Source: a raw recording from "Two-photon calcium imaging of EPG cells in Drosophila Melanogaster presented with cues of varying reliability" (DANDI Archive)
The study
The authors image EPG neurons, the head-direction (compass) cells of the Drosophila central complex, while flies receive visual and/or wind cues of varying reliability. They ask how cue reliability shapes the head-direction signal and how cues are combined and learned.

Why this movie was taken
It is one of many recordings, not chosen for what it shows. A head-fixed adult female (fly 62, 60D05/GCaMP7f) walks on an air-supported ball while a bright stripe rotates around her in open loop, independent of her turns; its speed, direction and position are not in the file. The protocerebral bridge, where EPG axons tile a row of glomeruli and each half maps the full circle, runs across the frame. Top: GCaMP7f fluorescence (brighter with calcium), mean of 12 planes. Bottom: same view, rise above each pixel's 20th percentile; leftover brain movement also shows there. 138 frames, 0 to 29.88 s, about 0.22 s apart, two volumes averaged per frame; rigid in-plane motion correction, smoothing, fixed contrast; bleaching uncorrected. Averaging planes hides depth. The view is rotated and may be mirrored; scale unknown. Cumulative heading (degrees): 0 at 0 s, -144 at 4 s, -58 at 7 s, -198 at 13 s, -388 at 18 s, -505 at 25 s, -504 at 27 s.

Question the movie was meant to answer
How does EPG activity in the bridge behave over time while a visual cue rotates independently of the fly's turning?

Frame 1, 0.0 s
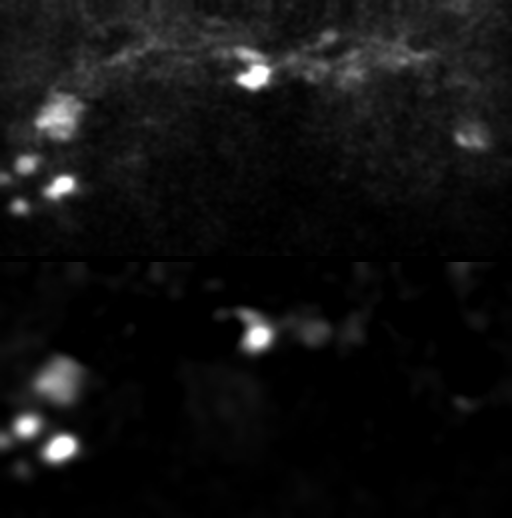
EPG neurons are the fly's compass. Each takes input in one wedge of the ring-shaped ellipsoid body and sends its axon to one glomerulus of the protocerebral bridge (PMC5440168). Recurrent excitation and broad inhibition normally confine activity to one bump on the ring, which becomes two bumps in the bridge, one per half, about eight glomeruli apart. From other work, turning signals shift the bump through PEN neurons (PMC5440168), while plastic inhibitory inputs from visual ring neurons anchor it to landmarks (PMC12724720). A stripe rotating independently of her turning sets these signals in conflict: the compass could follow her turns, be pulled by the stripe, or drift.

At this moment calcium is concentrated rather than spread along the bridge. GCaMP7f is raised in the outermost glomerulus of one half and, more weakly, in glomeruli just across the midline in the other. These sites lie about eight glomeruli apart and serve neighbouring wedges, so both halves probably report one bump. The brightest signal is a compact spot at the midline, and it is unclear whether that belongs to the bump. The compact round signals beyond the outermost glomerulus are probably EPG cell bodies. One frame cannot show whether their brightness reflects activity, whether the bump is moving, or which cue controls it.

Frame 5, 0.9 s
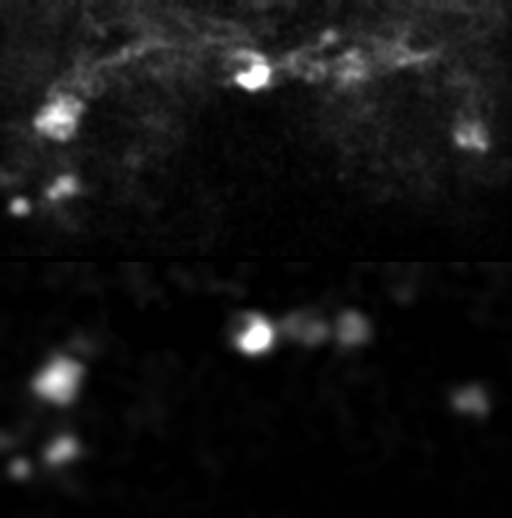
The compass holds its direction, with small leans. EPG calcium stays in the outermost glomerulus of one half and beside the midline in the other. First the bump leans inward: the outermost glomerulus brightens, its inward neighbour rises faintly, and a glomerulus farther from the midline in the opposite half joins in, most clearly around 0.4–0.7 s. By 0.9 s it leans back: those additions ease and the far outer end of that opposite half brightens, as expected if the bump now straddles the point where the inner and outer ends of a half meet on the ring. Both halves lean the same way, so one ring bump is probably wobbling by less than a glomerulus. She turned only about 18° in the first second, so this cannot separate self-motion from stripe input.

One cell body vanishes and another dims sharply within a single frame, probably too fast for calcium decay in a soma, so their initial brightness was probably brain movement and says nothing about bump membership. Some of the early axonal rise may share that cause.

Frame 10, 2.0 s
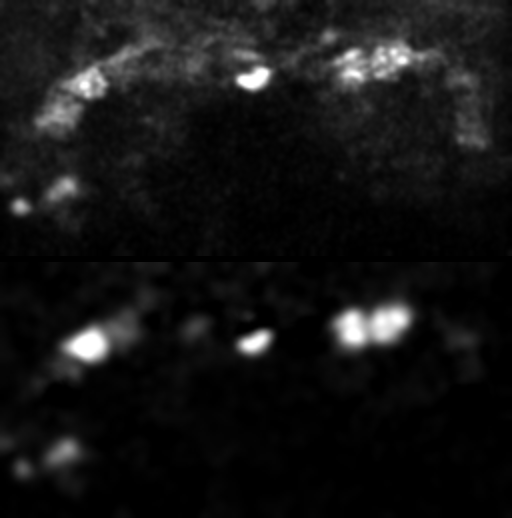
The compass changes direction. EPG activity holds until about 1.3 s, then shifts within about 0.6 s and settles. In one half calcium passes from the outermost glomerulus to its inward neighbour; in the other it moves outward from beside the midline into two brighter glomeruli, while the far outer end goes quiet. Both halves therefore shift the same way along the bridge, as expected for one bump moving around the ring and now clear of the inner–outer join. Old and new sites overlap at 1.5 s, favouring a rapid slide between neighbours, although slow GCaMP decay and volume averaging could also blur a jump.

The shift is about two glomeruli, close to 90°. Between 1 and 2 s her net turn is only about 20°, so steady turning is too slow; a brief turn and counter-turn acting through PEN neurons could suffice, as could a pull from the stripe. The compact midline signal stays bright after the bump leaves, so most of it is probably not the bump.

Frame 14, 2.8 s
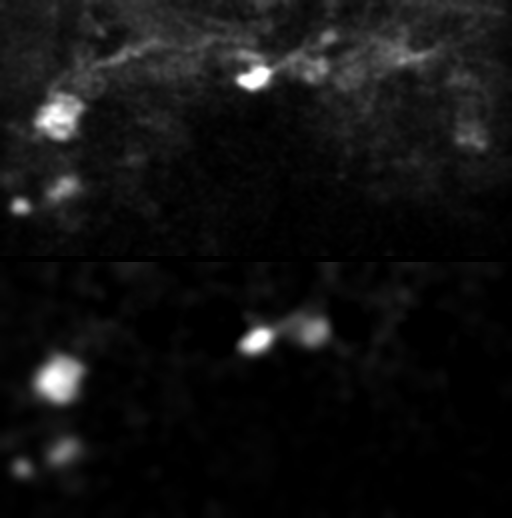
The compass swings back: the EPG bump reverses its last shift and returns roughly to where it began. In one half calcium leaves the inner neighbour for the outermost glomerulus; in the other it fades from the two bright glomeruli while the one nearer the midline rises. Both halves again move the same way along the bridge, so this is one ring bump moving, probably by about one to two glomeruli. Old and new sites are active together at 2.2 s, the new ones dominate by 2.4 s, and the bump then holds through 2.8 s. The old sites are nearly dark by 2.6 s, so inhibition probably silenced them promptly.

A stripe rotating steadily one way would not by itself explain a reversal. Opposing brief turns acting through PEN neurons, a change in stripe direction, or the network slipping between competing estimates could. The compact midline signal stays constant throughout, supporting its exclusion from the bump.

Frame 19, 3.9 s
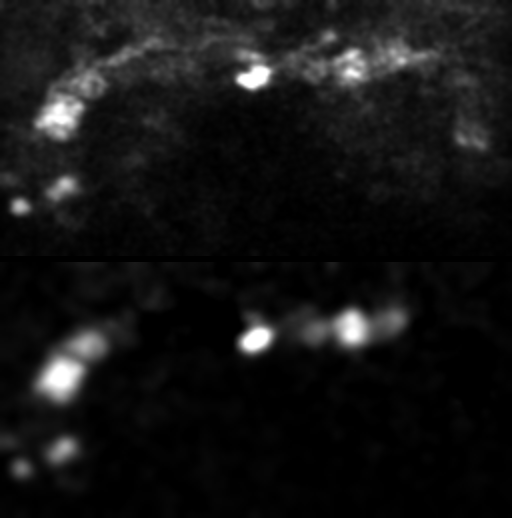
The compass leaves its held direction again, and the EPG bump moves the same way as in the first shift. Calcium is steady until about 3.3 s. From 3.5 s the second-outermost glomerulus in one half rises, while in the other half two glomeruli farther out from the midline brighten, mostly by 3.7 s. Both halves agree in direction, but the bump's centre moves only about 30°, less than one glomerulus.

This time the outermost glomerulus does not go dark; it stays bright, so lingering indicator alone cannot explain it. The bump has widened and total activity has risen, probably because it is still in transit or because drive from walking or the stripe has increased.

The shift coincides with a fast turn: 80° of her 144° falls between 3 and 4 s. That timing fits PEN neurons pushing the bump during the turn, yet the bump moves less than half as far as she does and lies no more than one glomerulus from its 2.8 s position. A low turning gain or an opposing pull from the stripe could explain the shortfall.

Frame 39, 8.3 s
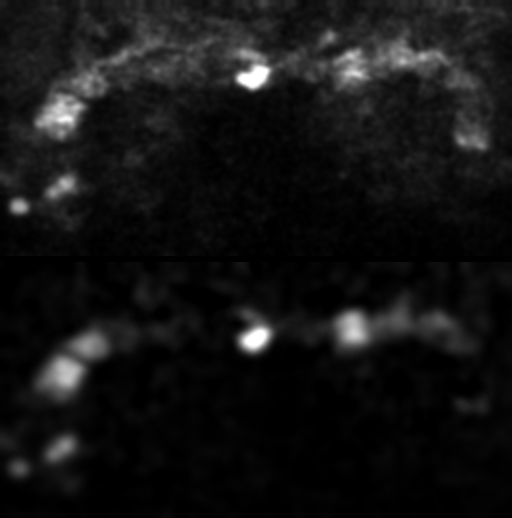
The compass swings backward, splits, then re-forms near its starting direction and leaves it again. From 4.6 to 5.2 s EPG calcium spreads from the outermost glomerulus across the inner–outer join, into inner glomeruli and the opposite far end. At 5.5–6.1 s activity is split: the second-outermost glomerulus pairs with two away from the midline opposite, while inner glomeruli pair with the outer end opposite. The outermost glomerulus between these peaks is weak, and so is its partner beside the opposite midline, so the gap is probably real even though nearby cell bodies dim too. The two peaks may be competing estimates, or one arriving as another fades.

By 6.3 s the outermost glomerulus and its partner have regained calcium, with the join still active, so the bump re-forms between the peaks. Total activity is low near 7.2 s, and by 8.3 s the bump resembles 3.9 s, but dimmer.

She turned back 86° between 4 and 7 s, then 44° the other way by 8 s. The bump's backward swing and later departure match those directions, suggesting self-motion contributes. But before the split the bump moved more than 100° while she turned about half that, so turning at unit gain is not enough.

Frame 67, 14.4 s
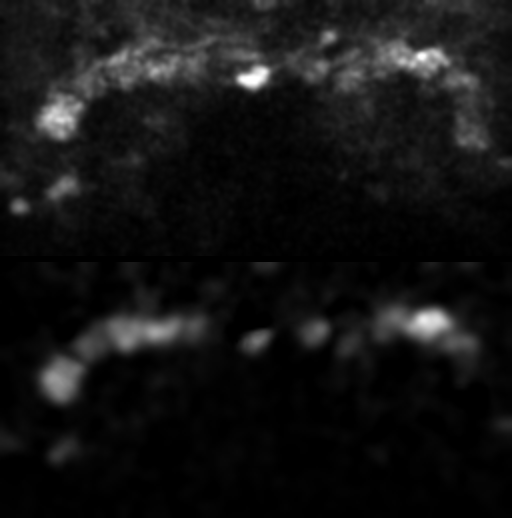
The compass jumps far around the ring twice, about four seconds apart. Between 8.3 and 9.4 s EPG activity leaves the outermost glomerulus and spreads inward in one half and toward the outer end in the other. At 9.4–9.8 s two peaks stand out in each half, three glomeruli apart; by 10.3 s the glomeruli between them have filled in, making one broad bump nearly opposite its starting direction. The outermost glomerulus and its partner by the opposite midline are both nearly silent, while a cell body near that half's outer end brightens as those by the outermost glomerulus dim. These paired changes point to real calcium, although movement may add to them.

The broad bump then fades in place, and the outermost glomerulus and its partner rise by 11.8 s. No sweep crosses the glomeruli between on either side, so this looks like a jump and a full lap is unproven. The sequence repeats: the 8.3–8.7 s pattern is back at 12.4–12.9 s and the two-peaked one at 13.5 s. By 14.4 s the middle glomeruli dominate while the starting pair is already rising, perhaps two estimates coexisting.

She turned only about 10° while the bump moved more than 90° from 8.3 to 9.4 s, and about 70° over the four-second cycle. A repeating pull from the stripe is therefore more likely than self-motion.

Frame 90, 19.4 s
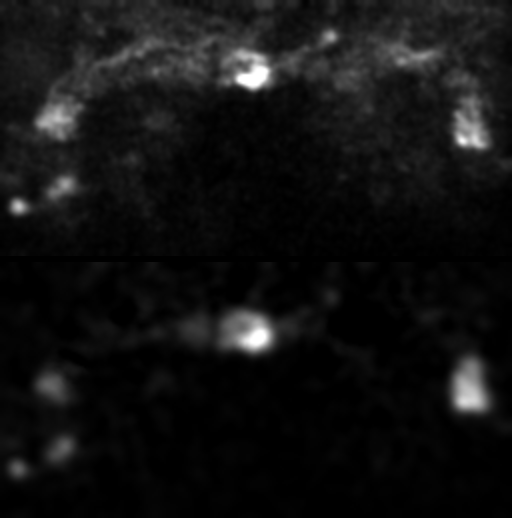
The compass fades to a diffuse state, sharpens, and then runs backward around the ring. At 14.4–14.8 s EPG calcium still peaks strongly in the middle glomeruli of both halves, with the outermost glomerulus and its partner beside the opposite midline as a second peak. From 15.3 to 17.0 s it is weak and spread along both halves, as if no single direction wins. Outermost glomerulus and partner dim together at 16.1 s, so the dip there is probably real.

By 17.5 s a clear bump occupies the second- and third-outermost glomeruli with their partners opposite. It moves to the outermost glomerulus and the one by the opposite midline by 18.5 s, with the rest nearly dark, probably through recurrent excitation and broad inhibition. By 19.4 s the innermost glomerulus and the opposite far end dominate, so it crossed the inner–outer join. Both halves agree throughout this continuous sweep of roughly 190° in two seconds. The innermost glomerulus surrounds the compact midline signal, so midline brightness can include the bump here.

Her turning does not predict this. Her fastest sustained turn, about 140° between 14 and 16 s, brings no matching sweep and overlaps the start of the diffuse state. The backward sweep comes while she turns only about 40°, in the same sense as before. Stripe drive is more likely, although unseen brief turns remain possible.

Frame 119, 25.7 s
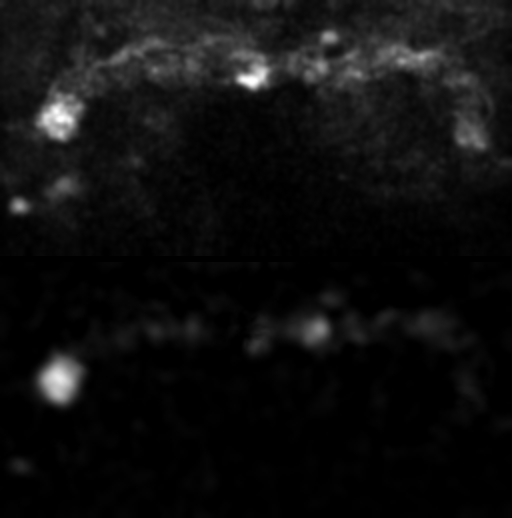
The compass continues backward, jumps to its starting direction, and then passes through several short-lived states. From 19.4 to 21.4 s EPG calcium moves outward from the innermost glomerulus in one half and inward from the far end in the other, continuing the same sweep. Between 21.4 and 22.0 s these sites fade while the outermost glomerulus and its partner beside the opposite midline light up, without a sweep through the glomeruli between.

That direction holds only to about 22.7 s; by 23–24 s the bump straddles the inner–outer join. At 24.4–24.7 s it is a single sharp bump in the second-outermost glomerulus and its partner. A second peak then rises in inner glomeruli and the opposite outer end, so activity is split at 24.9–25.3 s, weak and spread at 25.5 s, and back in the starting pair at 25.7 s. The peaks may have merged, but no gradual approach is seen. Both members of the starting pair are weak during the split, so it is probably real, although cell bodies and the midline signal also dim.

The starting direction has now recurred near 18.5, 22.2 and 25.7–26 s, about every 3.7 s, while she turned only about 60° from the first to the second and 45° from the second to the third. A stripe circling at that rate would explain the rhythm better than her turning.

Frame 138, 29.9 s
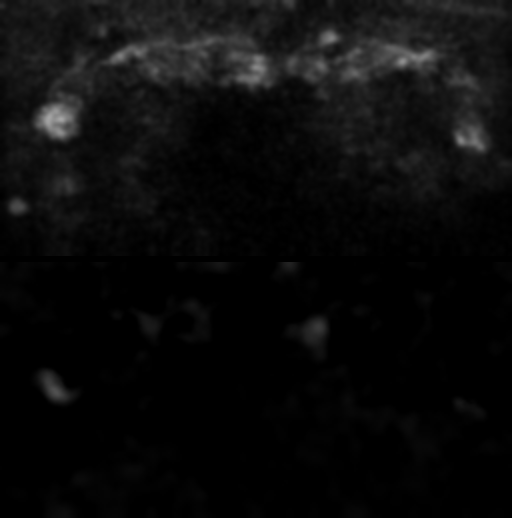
The compass sharpens, crosses the inner–outer join, then broadens and loses amplitude. At 26.4 s EPG activity is confined to the outermost glomerulus and the one beside the midline opposite, probably because inhibition has silenced the flanks. By 27.0 s both fade while the innermost glomerulus and opposite far end rise. By 28.8 s activity has spread from those sites into middle glomeruli and inward from the far end. Both halves agree on one continuous backward shift of roughly 180° in about 2.4 s, like the one that began near 17.5 s.

At 29.4–29.7 s that broad bump fades and the original pair reappears, weaker than before and without a visible sweep, again about 3.6 s after its last appearance. The outermost glomerulus and its partner return together, so this is probably real calcium. The late loss of amplitude is less certain, because cell bodies and the midline signal also fade, as bleaching or a change of depth would cause.

Her net heading stays within one degree at 25, 26 and 27 s, yet the bump gathers at the starting pair and then crosses the join. Sustained turning therefore cannot drive this part; brief opposing turns would have to cancel every second. The regular rhythm favours a pull from the stripe, although without stripe position drift cannot be excluded.

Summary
EPG neurons hold the fly's heading as one calcium bump on the ellipsoid-body ring, copied into both halves of the protocerebral bridge. In other work, PEN neurons shift it during turns (PMC5440168), and visual ring neurons anchor it to landmarks (PMC12724720).

Here the bump held a starting direction until about 1.3 s, moved about two glomeruli by 2.0 s, returned by 2.8 s and moved off slightly by 3.9 s, during a fast turn. It swung backward, split at 5.5–6.1 s and re-formed near its start by 7 s. From 8.3 to 9.4 s it spread to the far side of the ring, then faded there and reappeared at its start at 11.8 s; this repeated about four seconds later. EPG activity was weak and spread out from 15.3 to 17.0 s. From 17.5 to 21.4 s the bump ran backward around more than half the ring, then jumped to its start by 22.2 s. It split at 24.9–25.3 s, regained its start by 25.7 s, ran backward again to 29 s, and returned weakly at 29.7 s. The two halves agreed throughout, so these changes are mostly real calcium; bleaching or a depth change makes the late amplitudes uncertain.

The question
The movie answers this partly. While the stripe rotated, the EPG bump was never settled for long, and it moved with a rhythm: the whole bridge pattern tends to recur about every 3.8 s (4.1 s early, 3.8 s later). Within a cycle the path varied: sometimes a forward spread, later backward sweeps, with jumps back to the starting direction.

Turning alone does not account for it. In the first eight seconds the larger swings often matched the direction of her turns, but not their size. Later the bump moved more than 90° within 1.1 s while she turned about 10°, ran backward although her net turning kept its sign, and moved from 25 to 27 s while her net heading stayed within one degree. Other open-loop recordings of this experiment, including one from this fly, also show regular cycling, with periods of about 1.9, 5.9 and 11.7 s. In the fastest, the fly made less than one turn during roughly 15 bump cycles. So the stripe probably drives the rhythm here too, circling in about 3.8 s, with weaker self-motion input and unstable tracking. Stripe position is missing and heading is sampled once a second, so this remains an inference.

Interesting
1. The bump revisits one direction, the outermost glomerulus with its partner beside the opposite midline, near 2.8, 7.0, 11.8, 14.6, 18.5, 22.2, 26.2 and 29.7 s, 3.8 s apart on average. Confident of the recurrence, moderately confident that the stripe causes it. The same direction is also the most occupied in this fly's slower recording, so the network may favour it as well. Test: align EPG phase to stripe position, vary stripe speed, and repeat in darkness.

2. The bump often reaches the far side of the ring and then reappears at the start without a visible sweep, and it is split near 5.5, 9.5, 13.5 and 24.9 s. The stripe-driven and self-motion estimates could be competing, or the cue may be moving too fast for the bump to follow smoothly. Moderately sure of the split peaks, since both halves show them; unsure of the cause. Test: image the ellipsoid body faster with a second, calcium-independent marker, while varying stripe speed and cue conflict.

3. EPG activity changes from diffuse (15.3–17.0 s) to narrow (18.5 s), and the diffuse state begins during her fastest sustained turn. This could reflect conflict between turning and the stripe, arousal, or confidence in the cue. Moderately sure of the change, unsure of the link. Test: compare bump width with turning speed and stripe contrast, and silence the inhibitory Δ7 neurons.

